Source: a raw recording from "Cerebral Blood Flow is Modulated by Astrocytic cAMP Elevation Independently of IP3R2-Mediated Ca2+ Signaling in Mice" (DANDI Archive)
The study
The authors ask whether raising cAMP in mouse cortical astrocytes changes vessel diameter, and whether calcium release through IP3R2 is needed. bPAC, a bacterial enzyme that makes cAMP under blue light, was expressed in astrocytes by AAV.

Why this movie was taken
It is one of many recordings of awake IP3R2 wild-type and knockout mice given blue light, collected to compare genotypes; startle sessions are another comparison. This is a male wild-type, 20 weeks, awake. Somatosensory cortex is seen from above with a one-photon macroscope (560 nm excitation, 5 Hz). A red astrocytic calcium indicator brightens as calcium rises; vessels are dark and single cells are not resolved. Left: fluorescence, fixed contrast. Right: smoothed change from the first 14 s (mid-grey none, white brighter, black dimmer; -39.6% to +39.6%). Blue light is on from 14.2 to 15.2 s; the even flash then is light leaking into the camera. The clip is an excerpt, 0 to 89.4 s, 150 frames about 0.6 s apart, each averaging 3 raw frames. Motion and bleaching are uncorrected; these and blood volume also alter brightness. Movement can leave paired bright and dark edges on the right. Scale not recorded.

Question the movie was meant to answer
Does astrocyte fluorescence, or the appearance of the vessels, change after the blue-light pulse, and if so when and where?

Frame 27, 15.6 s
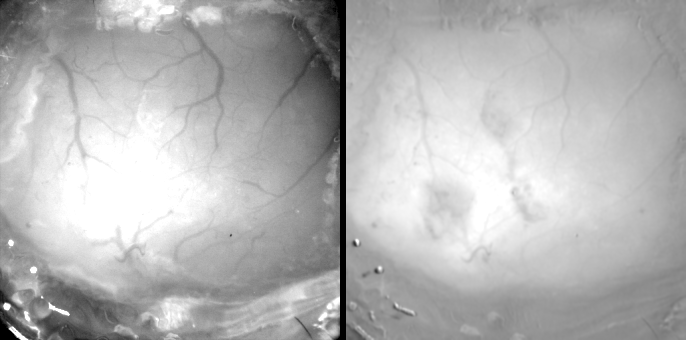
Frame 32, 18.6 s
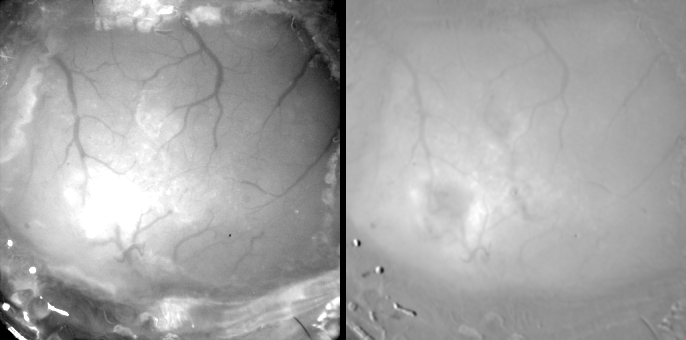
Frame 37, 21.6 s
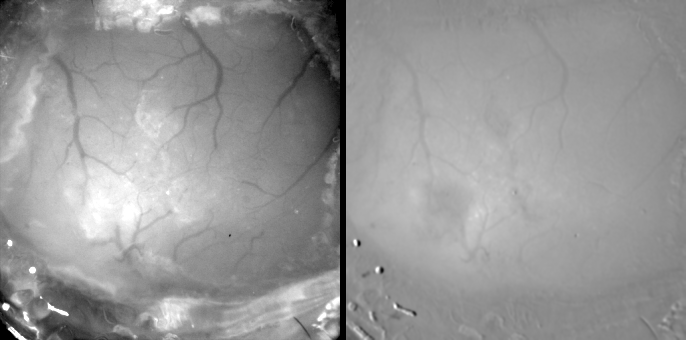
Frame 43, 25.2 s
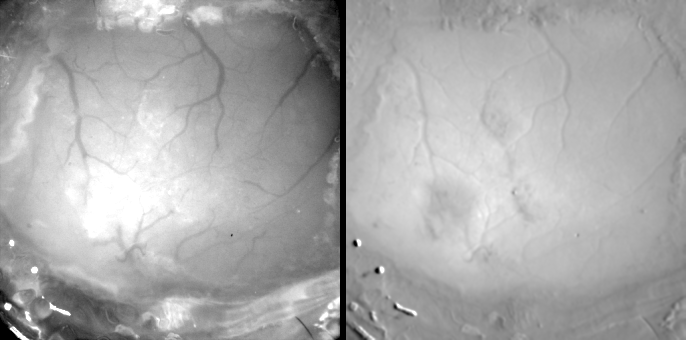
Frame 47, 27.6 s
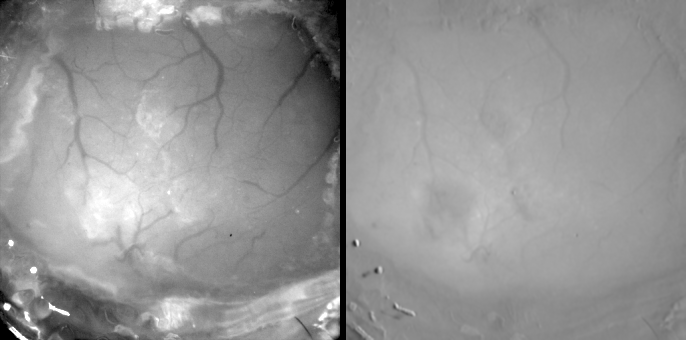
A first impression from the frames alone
A hotspot beside the lower patch marks the light-evoked surge but is nearly absent from a later movement-linked surge of similar size. The strip is the brightest part of the change map at 17.4-18.6 s. It still stands out at 20.4-22.8 s, when the cortex is about 13% above baseline. It is visible again at 25.2 s, probably because the second surge rides on a residue. At 33.0 s the cortex is again near 15% up, yet the strip hardly differs from its surroundings. If the strip only had higher indicator expression, its relative gain should be the same in every event. This weakens the earlier reading of one map of response strength. It suggests that the post-pulse signal contains a local component that movement does not recruit and that decays over about 10-15 s. Inferred candidates are cells with more bPAC or more blue light, store release lasting longer there, or slowly reverting indicator photoactivation. Other work puts bPAC's cAMP signal on a similar time scale, but cAMP is not measured here. The hotspot could help separate light-driven from arousal-driven signal within one animal.

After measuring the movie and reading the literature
Light and movement brighten different cortex patches
In one mouse filmed twice, a blue-light pulse brightened the astrocyte calcium indicator most in a small strip beside a bright patch of cortex, whereas in all eight later or earlier surges measured without light that strip stood out less; why is untested, and other mice did not clearly show the same.

The deciding controls are missing: no bPAC map, no blue light without bPAC, no cAMP signal. What follows establishes a pattern in one mouse, not its cause.

After the pulse a strip beside the lower bright patch stands above other cortex: +33% at 18.6 s, against +27% nearby and +14% far away. Earlier frames are clipped on the display. Measured from local baselines, strip/near is 1.21 after the pulse and 0.75-0.94 in 5 of 5 surges without light. Replacing one neighbour by 61 tiles gives the same answer: the strip beats all 61 after the pulse, and 4-53 of 61 otherwise. The 33 s surge is the closest, at 53 of 61, so the strip is reduced there rather than erased. A surge before the light also gives 0.75, so a strip left refractory by light is not the explanation. A fixed expression map is rejected.

A second recording of the same mouse, at a recorded younger age, repeats it: 1.16-1.36 after the pulse, 0.77-0.95 in 3 of 3 later surges. In total, 8 of 8 surges and 2 of 2 pulses fall on opposite sides. They come from one animal.

Other animals do not settle it. Regions chosen from the pulse suggested agreement, but that choice is circular. With regions chosen from later rises, the knockout agrees weakly, one wild type is inconsistent and another is against. I therefore keep the claim to this mouse.

'Movement-linked' also needs care. Clear movement precedes three of the five main surges, and a large movement comes 2 s before the pulse, so the pulse response is probably a mixture. Because no-light surges favour the strip less, mixing should weaken rather than create its excess (inference).

Could processing make it? Projection is a one-photon view from above, so depth and dilution by bright background shape each map, but identically for all events. Averaging three raw frames blurs onset and prevents a strict photoactivation test. The excerpt starts 14 s before light, limiting pre-pulse surges to one. Clipping hides the peak but not frames 33-39. None of these predicts a ratio that changes with event type.

Cause: the even light leak argues against extra blue light at the strip, and cortex brightens again after light-off, unlike simple photoactivation. Startle to light, direct light effects and blood volume remain possible. Locally stronger bPAC action is my preferred inference, at even odds.

The source paper was not available to read. The nearest paper opened, PMC10487464, faces the same light-versus-startle problem without surge maps in the passages read. What is left as new is modest: one mouse with two separable maps.

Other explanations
1. Fixed map of indicator expression: rejected, ratio changes between events; about 3%.
2. Indicator photoactivation: R-GECO1 photoactivates with half-lives 0.56-0.94 s in purified protein (PMC3586699); the indicator here is not named. Predicts decay from light-off, but the hot region rises 11.8 to 18.0 to 19.3% over 15.6-16.8 s in 82 and excess lasts >10 s. May contribute early; the strip's own rise in main is hidden by clipping. About 12% as main cause.
3. Light-induced startle: opsin-free mice also dilated vessels to LED light, which its authors attributed to seeing the light (PMC10487464). Likely part of the broad signal; a startle with a different map cannot be excluded. About 15%.
4. Direct blue-light, heat or blood-volume effect beside the vessels: not excluded; about 12%.
5. Variation among calcium events, by chance or state: 8 of 8 surges differ in the same direction, but only two pulses in one animal; about 8%.
6. Refractory strip after light: disfavoured by the pre-pulse surge (0.75), available in main only.
7. Size nonlinearity: disfavoured, 82 gives 1.21 with near cortex at +5.8% and 0.95 at +3.1%, though the sizes are not equal.
8. Projection, averaging or excerpting: see full report.

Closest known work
Nearest: PMC10487464 (passages opened): LED light on awake mouse cortex, wide-field vessel imaging, Opto-alpha1AR; opsin-free controls also respond. Similar preparation and the same light-versus-startle problem; differs in opsin and readout, with no surge maps in the passages read. Left as new: within one animal, light and no-light astrocyte surges differ in map.
PMC6981284 (passages opened): startle raises astrocyte Ca2+ while cAMP responses were rarely observed; no bPAC surge maps in the passages read.
PMC4169180 (passages opened): opto-beta2AR raises calcium in cultured astrocytes, largely through autocrine ATP; makes cAMP-to-calcium possible, in vitro.
PMC3586699 (passages opened), PMC13167472 (passages opened): photoswitching of red indicators.
PMC8019746 (passages opened): in vivo astrocyte Gq activation by blue light.
PMC12554215 (abstract only): red-light cyclase in cortical astrocytes.

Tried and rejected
Startle movie 83: no usable surge, about +/-0.5%. 
Hot/cold regions chosen from the pulse made the pulse look more focal in all three other animals, except one 75 surge (2.17 against 1.87); that choice is circular. Regions chosen from later rises: 76 pulse 2.42, 0.48 and 0.73 for three regions, higher than the other surges in 1 of 3; 75 pulse 1.50-1.62, below the 27 s surge (1.71, 1.82) and above others; knockout 1.75 v 1.39/1.13, 1.64 v 1.52/1.11, 1.39 v 1.35/1.26. Claim for other animals withdrawn.
Whole-map correlation does not separate events cleanly: 82 pulse to main pulse 0.94, to main 33 s 0.50, but 82 26 s surge to main pulse 0.84.
82 surges keep some centre weight: strip/far 1.83 and 1.58 (pulse 2.9-4.0), and the strip beats 52 and 46 of 61 tiles.
Unmixing gives a tail to about 40 s, then drifts. Pulse/3.6 s and pulse/33 s maps peak at the strip (7.96, 4.04; near 5.00, 3.13), raised across the patch; the dark ring centre is probably dilution by unresponsive background (inference).

